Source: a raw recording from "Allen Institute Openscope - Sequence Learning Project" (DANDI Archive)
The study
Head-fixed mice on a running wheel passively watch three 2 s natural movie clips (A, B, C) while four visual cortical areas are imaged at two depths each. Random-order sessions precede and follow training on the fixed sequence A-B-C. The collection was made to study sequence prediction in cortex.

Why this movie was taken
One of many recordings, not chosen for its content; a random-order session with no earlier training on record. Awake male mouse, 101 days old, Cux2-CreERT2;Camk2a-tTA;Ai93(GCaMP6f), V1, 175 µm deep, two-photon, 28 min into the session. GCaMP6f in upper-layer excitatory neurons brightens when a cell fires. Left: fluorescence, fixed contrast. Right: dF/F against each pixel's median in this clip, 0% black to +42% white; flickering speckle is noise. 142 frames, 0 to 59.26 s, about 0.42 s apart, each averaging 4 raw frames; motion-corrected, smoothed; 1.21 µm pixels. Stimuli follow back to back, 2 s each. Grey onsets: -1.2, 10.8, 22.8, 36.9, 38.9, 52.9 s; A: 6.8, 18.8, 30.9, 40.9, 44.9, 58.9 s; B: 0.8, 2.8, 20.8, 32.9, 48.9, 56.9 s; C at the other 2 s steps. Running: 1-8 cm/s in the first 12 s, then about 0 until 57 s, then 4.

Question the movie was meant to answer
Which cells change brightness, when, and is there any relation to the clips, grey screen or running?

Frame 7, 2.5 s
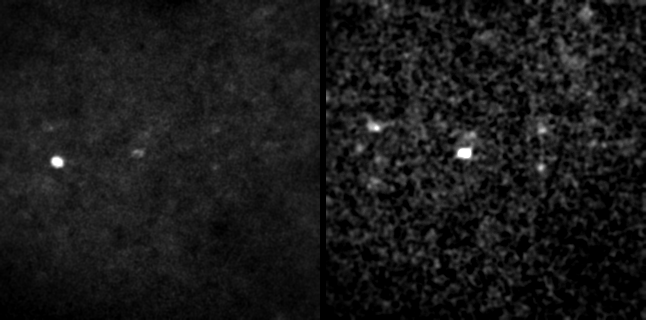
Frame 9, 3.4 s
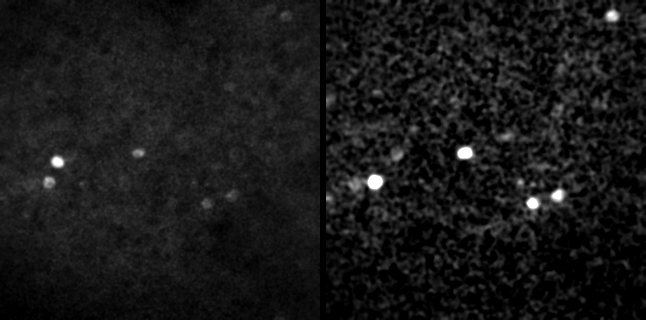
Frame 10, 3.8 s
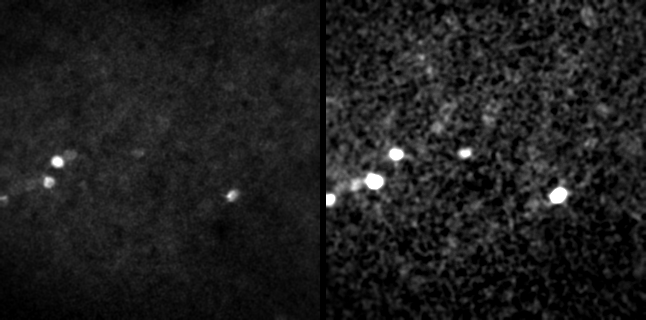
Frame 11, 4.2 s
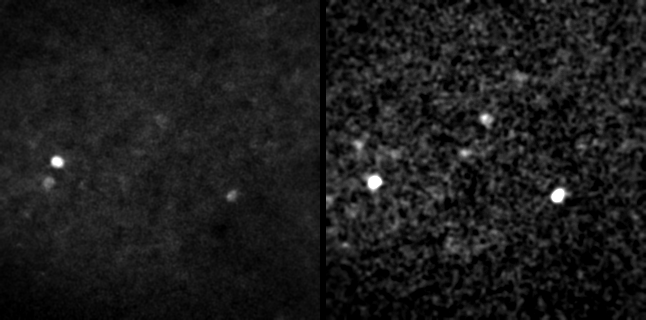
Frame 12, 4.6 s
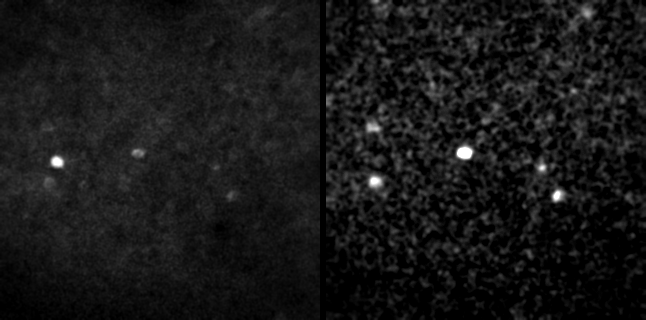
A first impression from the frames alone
A fixed late-B cell changes partners with behavioural state. Seen: the central neuron fires at the end of all six Bs. In the three running Bs (2.5, 4.6, 58.8 s) the small soma near the bright cell rises with it and the distant soma does not. In the three still Bs (22.7, 34.9, 50.9 s) the distant soma joins instead. The moment of the clip stays the same while the ensemble marking it changes. Inference: state may select which cells read out a clip moment, not only scale them. Caveat: a weak spot at 34.5-34.9 s lies about one soma diameter from the small soma and could be that cell. Gaze, arousal and chance are not excluded with three trials per state.

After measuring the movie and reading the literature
Running and still trials light different V1 cells
In one minute of recording, the same mouse visual-cortex neuron fired at the end of all six showings of a clip, with one faint cell joining it mainly when the mouse ran and another only when it sat still, but six trials, and a later still session in which that last cell stayed silent, cannot show that running causes the change.

The tests this claim most needs, many B trials in each state with pupil and gaze, cannot be run here. The one held-out test came out against it for the distant soma: in the same mouse and V1 field six days later, always still, that soma was silent in 10 of 10 Bs.

What is seen in this minute is nevertheless mostly as described. The central neuron fires late in B in 6 of 6 showings, about four times more strongly in the three running trials (180, 114, 118 against 18, 48, 38%). The small soma rises in all three running Bs (32, 22, 27%) and in one still B (11, 0, 5%). The distant soma rises in all three still Bs (38, 65, 48%) and in no running one. A clean swap thus holds in 5 of 6 trials; at 22.7 s both partners are active. The distant soma is also not tied to B: only 3 of 7 event onsets are late-B, and its event at 8.0 s falls in slow movement.

Sub-pixel motion, focus at the two partners, neuropil and ROI size do not explain the pattern. Averaging four raw frames hides the order within an event and may distort small amplitudes, but cannot erase a 40-65% response. The short excerpt is the real limit.

Across the field, 6 of 73 active ROIs separate running from still Bs, against at most 1 for each of nine other splits; 4 with one frame per trial. In the all-still session the same count never exceeds 1. A stricter phase-binned count was less clear, giving up to 2 on another split here and up to 3 in the still session. Ten splits can never give p below 0.1, and running is confounded with trial block.

The small soma follows the central cell (r 0.89) and may be simple gain; only the distant soma needs an opposite sign. On the later day the central cell fired in 9 of 10 Bs at up to 113% without running, so its amplitude is not set by running alone; the small soma fired in 1 of 10. The LM movie of this mouse shows no clean swap.

I read this as ordinary both-sign modulation on top of sparse, unreliable movie responses. The cause, whether running, arousal or gaze, is untested. The nearest opened paper, PMC8967903, already reports V1 cells tuned positively and negatively to running; PMC9481246 reports state-dependent similarity of movie responses. What remains is an example at one clip moment in one mouse. No source paper was found.

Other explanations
1. Trial-to-trial unreliability plus picking the best cells, about 0.2. FOR: a cell active in 3 of 6 trials matches the true split by chance 1 time in 20, with 73 ROIs to choose from; an LM ROI at (4,14) switches within both states; D fails on day 7. AGAINST: D's responses are 16-28 sd and about 0 otherwise; 4-6 ROIs on the true split against at most 1 elsewhere.

2. Gaze or pupil change with running moves the image over receptive fields, about 0.13. FOR: could swap cells at a fixed moment. AGAINST: P stays locked in 6 of 6. No eye data, so untested.

3. State truly selects alternative ensembles that mark a clip moment, about 0.05. FOR: D and S move oppositely. AGAINST: overlap at 22.7 s; D 0 of 10 on day 7.

4. Preceding or following stimulus, under 0.02. D-positive Bs follow A, A, C and precede grey, C, C; D-negative Bs follow grey, B, C and precede B, C, A. No class separates them cleanly, though two of three D-positive Bs follow A and two precede C.

5. Motion, focus, neighbour or neuropil bleed, under 0.02.

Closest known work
Nearest opened: PMC8967903 (passages), Allen Brain Observatory calcium imaging, natural movies included: all regions including V1 have many cells tuned positively and many negatively to running. Same: both signs in V1 excitatory cells. What is left here: only that the two signs occur at one moment of one 2 s clip, beside a cell that fires in all six trials; an example, not a new kind.

PMC9481246 (passages): similarity of V1 population responses to repeats of one movie drops when running or pupil changes. Differs: Neuropixels, 1 s bins, no named partner cells.

PMC13082715 (passages): running changes gain separately for parts of a cell's tuning. Differs: grating direction-speed tuning.

PMC8397750 (passages): sparse, time-precise movie episodes whose gain changes over weeks; fits P lasting and D vanishing after 6 days. Differs: no running comparison.

PMC8397766 and PMC9020820: abstracts only.

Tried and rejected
- Motion, bleaching, focus at S and D: rejected.
- Neuropil or ROI choice: rejected.
- Spot at 34.5-34.9 s being S: rejected.
- Pure common gain: rejected for D, not for S.
- Display averaging: each frame averages 4 raw frames (about 0.42 s), so the order of P, S and D within an event is unresolved, and single-frame amplitudes depend partly on sampling phase. This could bend the ratio of small responses such as S; it cannot turn D's 38-65% into 0%. The movie is single-plane, no projection. It is a 60 s excerpt (raw frames 16019-16586 of 40018), and an excerpt with three trials per state can produce such a split by chance.
- Day-7 re-identification: field registers at (3,-5) px, score 0.71 against about 0.1 for unrelated fields; local match P 0.86, S 0.82, D 0.77. Seven positions tried around D: none responds consistently; isolated hits are z 5.7 at (268,19) and z 4.0 at (277,34), one trial each. With a different smoothing, the best pixel within 15 px reached z 5.9 and 5.0 in two of nine trials, at differing places. A wrong re-match or depth change for D is not excluded.
- LM movie: no clean swap; at most two ROIs separate on any split.

